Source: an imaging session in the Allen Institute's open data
# Three beats to a flash: a 4 Hz rhythm in the visual cortex of a still mouse

In this mouse, neurons of primary visual cortex were most active, on average, when a repeatedly flashed picture was no longer on the screen. While the animal sat still, the picture lowered their mean activity. Activity surged when the picture vanished, fell again, and then surged a second time against a blank screen. Together with a brief response to picture onset in the deeper cells, this made three beats per flash, roughly four per second.

Neurons differed in the beat they favoured, and two of the groups were concentrated at depths only 35 µm apart. Running removed the rhythm, and a change of picture filled its first trough for one flash. All measurements below come from one session in one animal. Results from other work are marked as such.

## The circuit and the experiment

Primary visual cortex (V1) receives the retinal image by way of the thalamus. Thalamic input is strongest in layer 4 and spreads to layers 2 and 3 above it, where local excitation, inhibition and the animal's state shape the response.

The mouse, a seven-month-old female, expressed the calcium indicator jGCaMP8s in excitatory and inhibitory neurons alike, so the two cannot be told apart here. The indicator was tethered to ribosomes, which keeps it largely in cell bodies (Grødem et al., 2023). Two-photon imaging followed 3,195 neurons in eight stacked planes, each 400 µm wide, from 56 to 312 µm deep. Each plane was sampled 10.7 times per second. Activity is given as the percentage rise in fluorescence over baseline (ΔF/F), or as firing inferred from it.

The mouse was at a late training stage of a change-detection task. One of eight natural images appeared for 250 ms every 750 ms, with grey in between. It repeated until another image replaced it, and licking at that change earned water. The hour of 4,800 flashes was flanked by five minutes of grey screen on each side, and a short film ended the session.

The mouse was still for 70% of flashes and ran, at a slow 5 cm/s or so, for 13%. It responded sparingly but not at random, licking at 91 of 301 changes (30%) and at 2 of 45 sham changes (4%).

## 1. Repeated images make the still cortex ring

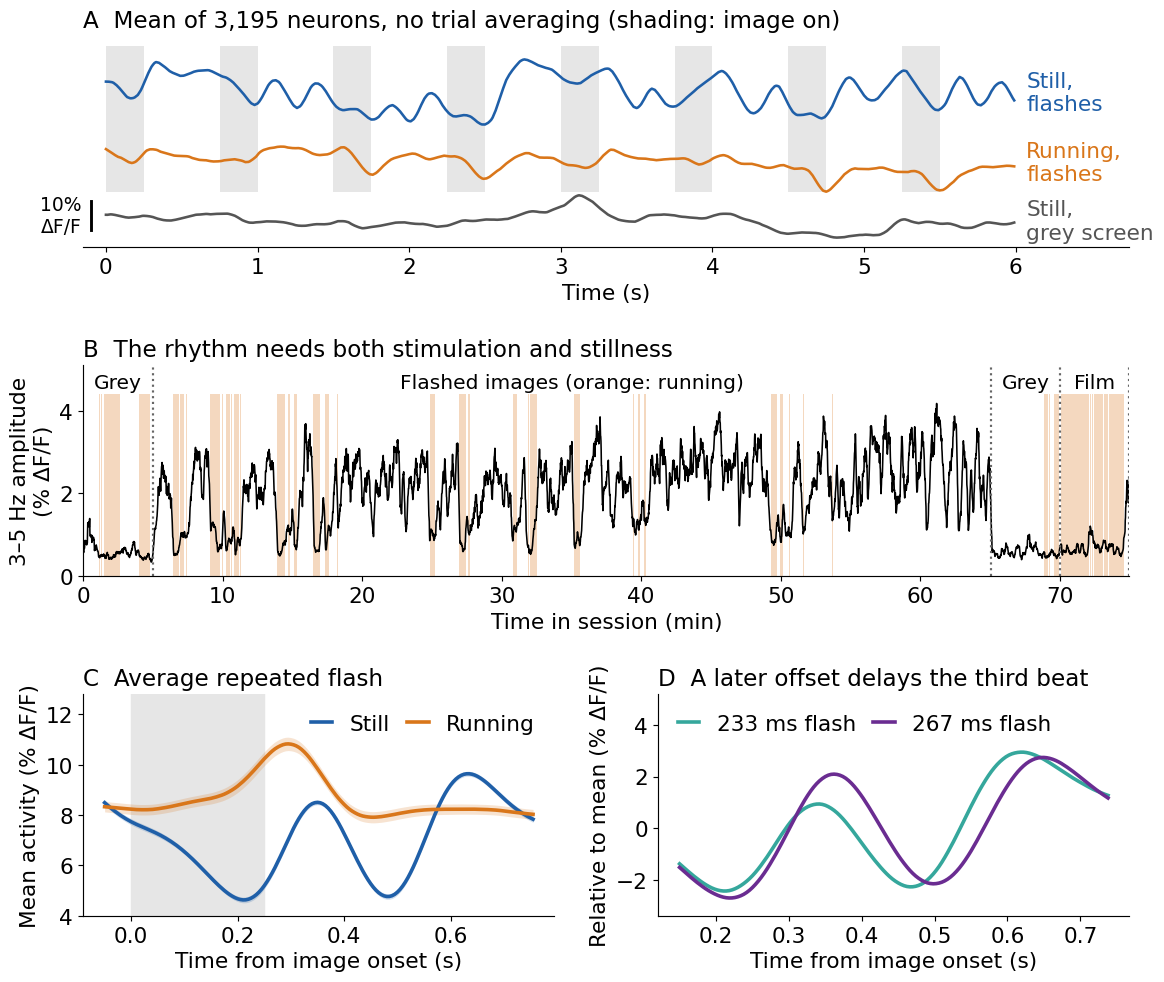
*Figure 1. A, six-second examples of population activity, with the flash examples taken from fairly rhythmic stretches. B, rhythm amplitude through the session. C, the average cycle for a repeated image. D, the cycle after slightly shorter or longer flashes.*

In the still mouse, a repeated image drove mean activity down to 4.6% ΔF/F at 0.21 s after onset. Activity rose to 8.5% at 0.35 s, just after the image disappeared, and fell to 4.8% at 0.48 s. It reached its highest value, 9.6%, at 0.63 s. In the two deepest planes an onset beat at 0.10 s completed the series.

Responses to onset and offset are ordinary. The third beat is the notable one, because nothing happens on the screen at that moment. It followed all eight images, and activity rose into it on 90% of single flashes, where chance would give half. The rise was significant in 81% of neurons. It remained so in 72% when the surrounding background fluorescence was subtracted in full, so it is not simply a shared glow.

The rhythm needed both visual stimulation and stillness. Population amplitude at 3–5 Hz was 2.6% ΔF/F during flashes in the still mouse, 0.9% during running, and 0.6–0.7% when the mouse sat still before a grey screen. Running left a single peak near image offset and cut the rise into the third beat from 5.5 to 0.2 percentage points. This argues against brain motion as the source, since motion should grow with running. Nor did licking produce the rhythm, which was about 15% weaker on repeats with licks.

Onset and offset fall a quarter of a second apart, so ordinary flash responses contribute to this frequency band. Yet similar bursts appeared without flashes, in some 16 seconds when the mouse sat still at the end of the film. Their amplitude was 2.0%, against 0.6% for the same scenes during running.

The rhythm returned slowly after a run. Its amplitude was 1.7% in the first five seconds and 2.8% after more than a minute of rest. It appeared to grow over the hour, but mostly because the mouse ran less. In well-rested periods it was 2.8% in the first quarter of the task and 2.9% in the last.

Other work has found visually evoked 3–5 Hz oscillations in the membrane potential of mouse V1 neurons (Einstein et al., 2017), and has tied such rhythms to waking state and the loop between thalamus and cortex (Nestvogel and McCormick, 2022). Similar oscillations emerge as a stimulus becomes familiar, and these have been modelled as a product of recurrent cortical synapses (Gao et al., 2021). The rhythm here is probably of the same family. Its slow return suggests control by arousal, which outlasts movement. One session cannot show whether training created it.

## 2. The third beat is timed from the image's disappearance

A late surge could be a rebound from the last stimulus or an anticipation of the next. An irregularity in the display helps to separate these. For much of the session, some flashes lasted 233 ms and others 267 ms, a difference of about 33 ms.

After the longer flashes the third beat came 30 ms later (95% interval 20–40 ms), with the mix of images held equal. It therefore followed image offset almost one for one, at a delay of about 0.37 s. A timer started by image onset, counting towards the next flash, would not shift in this way.

A likely mechanism is that the offset volley recruits inhibition, and cells rebound as it wears off. The offset beat itself moved by about 22 ms, not clearly less than the third, and grew after longer flashes. It is probably mainly a true response to offset, perhaps mixed with a rebound from the onset volley.

The ringing did not seem to sustain itself. On the one occasion when the flashes stopped, it died within a second or two. The flash cycle also happens to hold exactly three periods of a 4 Hz rhythm, so this protocol may set the exact frequency and drive the circuit near its resonance. That remains a guess until the flash rate is varied.

## 3. Cells at different depths favour different beats

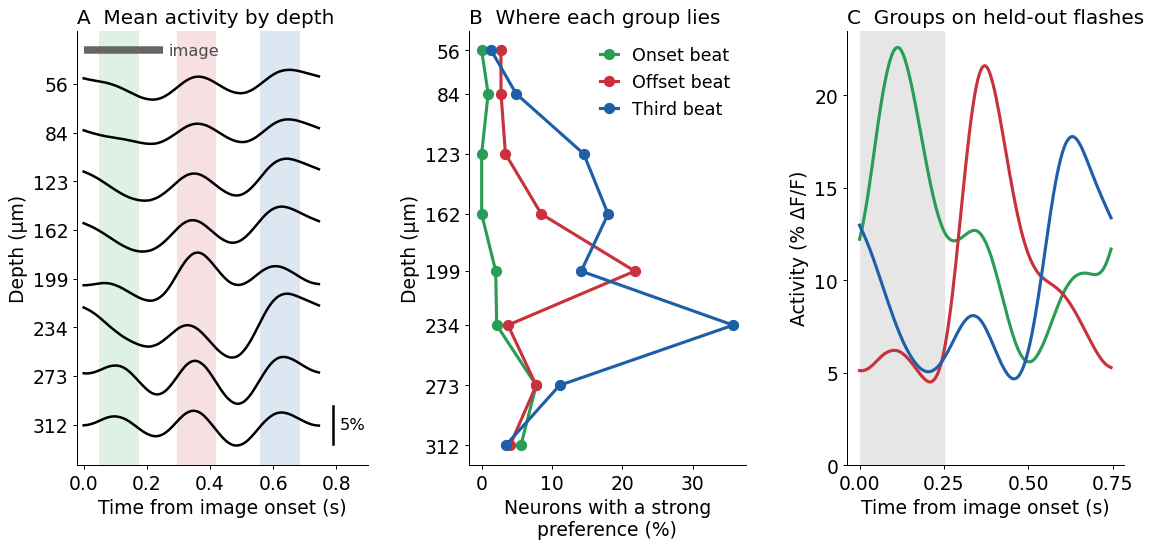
*Figure 2. A, the average cycle at each depth in the still mouse, with the three beats shaded. B, neurons whose best beat exceeded both others by at least 5 points of ΔF/F. C, the three groups, chosen on half of the flashes and shown on the other half.*

Neurons shared the troughs but favoured different peaks. The onset beat was the largest in 10% of cells, the offset beat in 36% and the third beat in 54%. This was a lasting trait. It agreed between the two halves of the task in 79% of neurons, and between two separate sets of four images in 75%, against 43% expected by chance.

Only about a quarter of cells had a strong preference, and these were sorted by depth. Strong onset cells made up 6–8% of the two deepest planes, but only 3 of the 1,398 neurons in the upper four. Strong offset cells made up 22% of neurons at 199 µm and just 4% at 234 µm. Strong third-beat cells showed the reverse, with 14% at 199 µm and 36% at 234 µm.

The step between these neighbouring planes was the most unexpected result of the session, though it rests on one field of view at each depth. Both groups were spread across the field, and the step survived full background subtraction. Cell bodies in the two planes were equally small, about 10.6 µm across, and similarly dense.

Running weakened both groups, but unequally. Offset cells still answered the image's disappearance, rising from 7% to 15% ΔF/F, about half their rise in stillness. Third-beat cells, which rose from 5% to 18% in stillness, dipped less and recovered earlier, from 8% to 12%, with no distinct third peak.

One possible explanation is two thin sublayers with different inputs. The upper would receive brisk thalamic signals about stimulus transitions, while the lower would be held down by inhibition and fire on release. Layer names are uncertain, however. The nominal depths suggest lower layer 2/3, but small packed cells lying above larger, sparser ones at 273–312 µm look more like layer 4 above layer 5.

## 4. A new image fills the first trough, for one flash

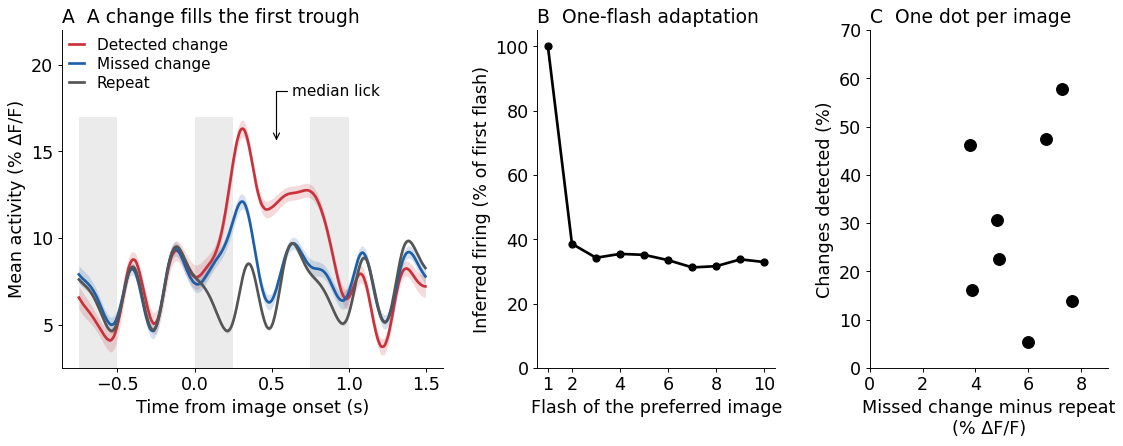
*Figure 3. A, population activity around repeats and changes when the mouse had been still, with flashes shaded. B, responses of image-excited neurons to successive flashes of their preferred image. C, the mouse's detection rate for each image against the cortical signal for missed changes at 0.18–0.28 s.*

When the image changed, the usual early dip became a rise. At 0.18–0.28 s, mean activity was 4.4% ΔF/F for repeats and 10.4% even for changes that the mouse missed. While the image was on, 41% of neurons were more active for a change than for the preceding repeat, and fewer than 1% were less active.

Nearly all of the adaptation happened in one step. In neurons excited by images, inferred firing to the preferred image fell to 39% of its initial value on the second flash, then stayed at 31–35%. Plain fluorescence, which carries over between flashes, fell less, to 80% on the second flash and eventually to about 62%. Adaptation was deepest in the upper four planes, where 22–28% of the firing remained, and mildest at 199 µm, where 46% remained.

The rhythm weakened on the change flash. After a miss it was back at full strength on the next flash, whereas after a detected and rewarded change it took about three.

Depressing synapses have been proposed as the short-term memory in this task (Hu et al., 2021). Inputs used by the last image are weakened, while a different image arrives through rested ones. That would explain the single step. The trough suggests a further ingredient: adapted excitation may lose to inhibition, so that a repeat becomes a net suppression. The change signal does not need the rhythm, though. During running, changes still evoked about 1.8 times the firing of repeats.

## 5. V1 registered most of the changes that the mouse missed

The mouse let 70% of changes pass, yet V1 carried the necessary information. A linear readout of the population, tested on held-out trials, named the new image correctly on all 306 changes, including the few that were rewarded automatically. A second readout flagged 80% of missed changes and 89% of detected ones as changes, while wrongly flagging 10% of repeats.

Detection ranged from 5% to 58% depending on the new image. The size of the cortical signal on missed changes did not track this (rank correlation 0.0, though across only eight images). Running mattered too, as the mouse caught only 3 of 35 changes while running.

In the still mouse, detected and missed changes began almost alike and then diverged. At 0.18–0.28 s, well before the typical lick at 0.5 s, activity was 13.3% ΔF/F on detected changes and 10.4% on misses. The difference held after allowing for the images, time in the session, and recent rewards and running. It also held on trials with no wheel movement.

This need not mean that a stronger sensory response caused the lick. On 62 repeats that drew a mistaken lick, the trough was also filled, to 9.9%, although the image had not changed. Part of the late activity may therefore reflect the decision or the preparation of movement, though a chance surge in V1 could equally have prompted those licks. A reasonable guess is that most misses arose beyond V1, in the animal's motivation or in how other regions used the signal.

A strong rhythm did not mark a lapse. The mouse detected 47% of changes that followed the strongest third of rhythms and about a quarter of those after the weakest third. This advantage nearly vanished (48% against 44%) once the half minute after each run was excluded. The safe conclusion is that the rhythm was compatible with doing the task.

## 6. Image preferences hold through the rhythm and through the hour

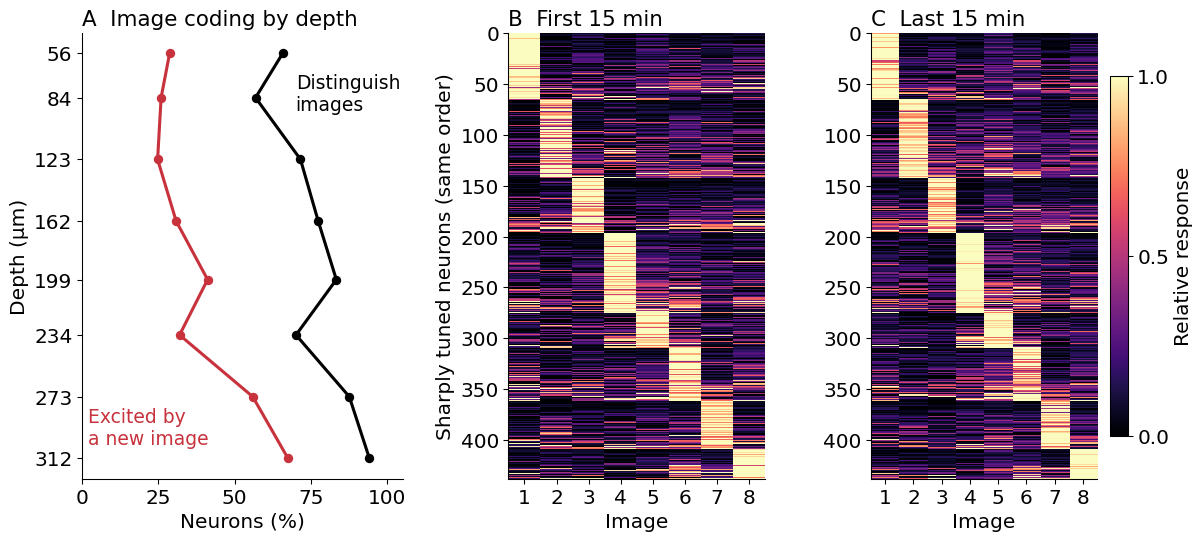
*Figure 4. A, neurons at each depth that distinguished the images, or were excited by at least one newly changed image. B and C, preferences of 438 sharply tuned neurons early and late in the task. Cells were chosen and ordered from the middle half hour.*

Activity depended on image identity in 77% of neurons, from 57% at 84 µm to 94% at 312 µm. Only 38% were clearly excited by any newly changed image, and 63% of those by just one. The film, during most of which the mouse ran, showed a similar gradient, with repeatable responses in 48% of cells at 84 µm and at least 98% from 199 µm down. Deeper cells were broadly the more faithful to the screen, perhaps because they receive more direct thalamic input. The gradient for images lay mainly in the quieter cells, however, and nearly vanished among the most active third.

The rhythm cost little information. Random sets of 100 neurons identified a repeated image on 87% of weakly rhythmic flashes and 82% of strongly rhythmic ones, where chance is 12.5%. Firing in the offset beat was itself selective, but it was not an echo of the onset response. A cell's image preferences at offset were repeatable (correlation 0.68) yet barely related to its preferences at the onset of a new image (0.10). Removing a picture reverses its local contrast changes, which probably recruits different receptive fields.

Preferences drifted little. Of 438 sharply tuned neurons, 83% had the same favourite image in the first and last quarter hour, compared with 89% between interleaved trials from the same periods. Across all selective cells, many of them weakly tuned, the figures were 45% and 51%. Preferred responses in the sharply tuned cells shrank by only 9%. A readout trained on the first ten minutes was 99.9% correct on the last ten. Adaptation thus removed about 60% of a response in one flash but hardly accumulated, as expected of synapses that recover between runs of an image.

## 7. The cortex is just as busy with nothing to see

In the still mouse, the flashes added little or no net activity. Near the start and end of the task, raw fluorescence was within about 2% of its level on the adjacent grey screen, and inferred firing was 13–16% lower. These comparisons are rough, since overall brightness wandered by about 20% over the session. Repeated images seem mainly to have rearranged activity in time.

Neurons that were active on grey tended to be active in the task (rank correlation 0.71). The grey-screen pattern of firing across cells resembled the third beat (0.72) more than the onset or offset beats (0.46 and 0.43), although this gap was smaller in plain fluorescence. Firing in the troughs resembled it almost as closely (about 0.65). The resting pattern may therefore persist beneath the whole cycle, with the onset and offset responses laid over it.

Pairs that fluctuated together on grey also tended to share trial-to-trial fluctuations in the task (correlation across pairs 0.32). Shared image preference predicted their resting coupling only faintly (0.06). That coupling, though noisily measured in a few minutes of grey, seems to reflect common state-related inputs more than a preference for the same pictures.

Running on a grey screen suppressed 32% of neurons and excited only 8%. The sparse cells at 56 µm were the exception, with 26% excited and 15% suppressed. At that depth many are probably inhibitory interneurons, which could contribute to the suppression below. During the task, running lowered inferred firing by 29% at 84 µm but raised it by 50% at 312 µm. Its effect was therefore not a uniform increase in gain. These running comparisons rest on few bouts, and changes in blood volume could contribute to them.

## What remains open

The session shows a circuit whose image preferences stay nearly fixed while its timing depends strongly on the animal's state. Inhibition and rebound are inferred here, since neither synaptic currents nor thalamic activity were recorded. Pupil size and facial movement were not available, so arousal is known only through running and licking. The most useful next facts would be whether the third beat exists before training, and whether the offset cells at 199 µm and the third-beat cells at 234 µm are distinct molecular types.

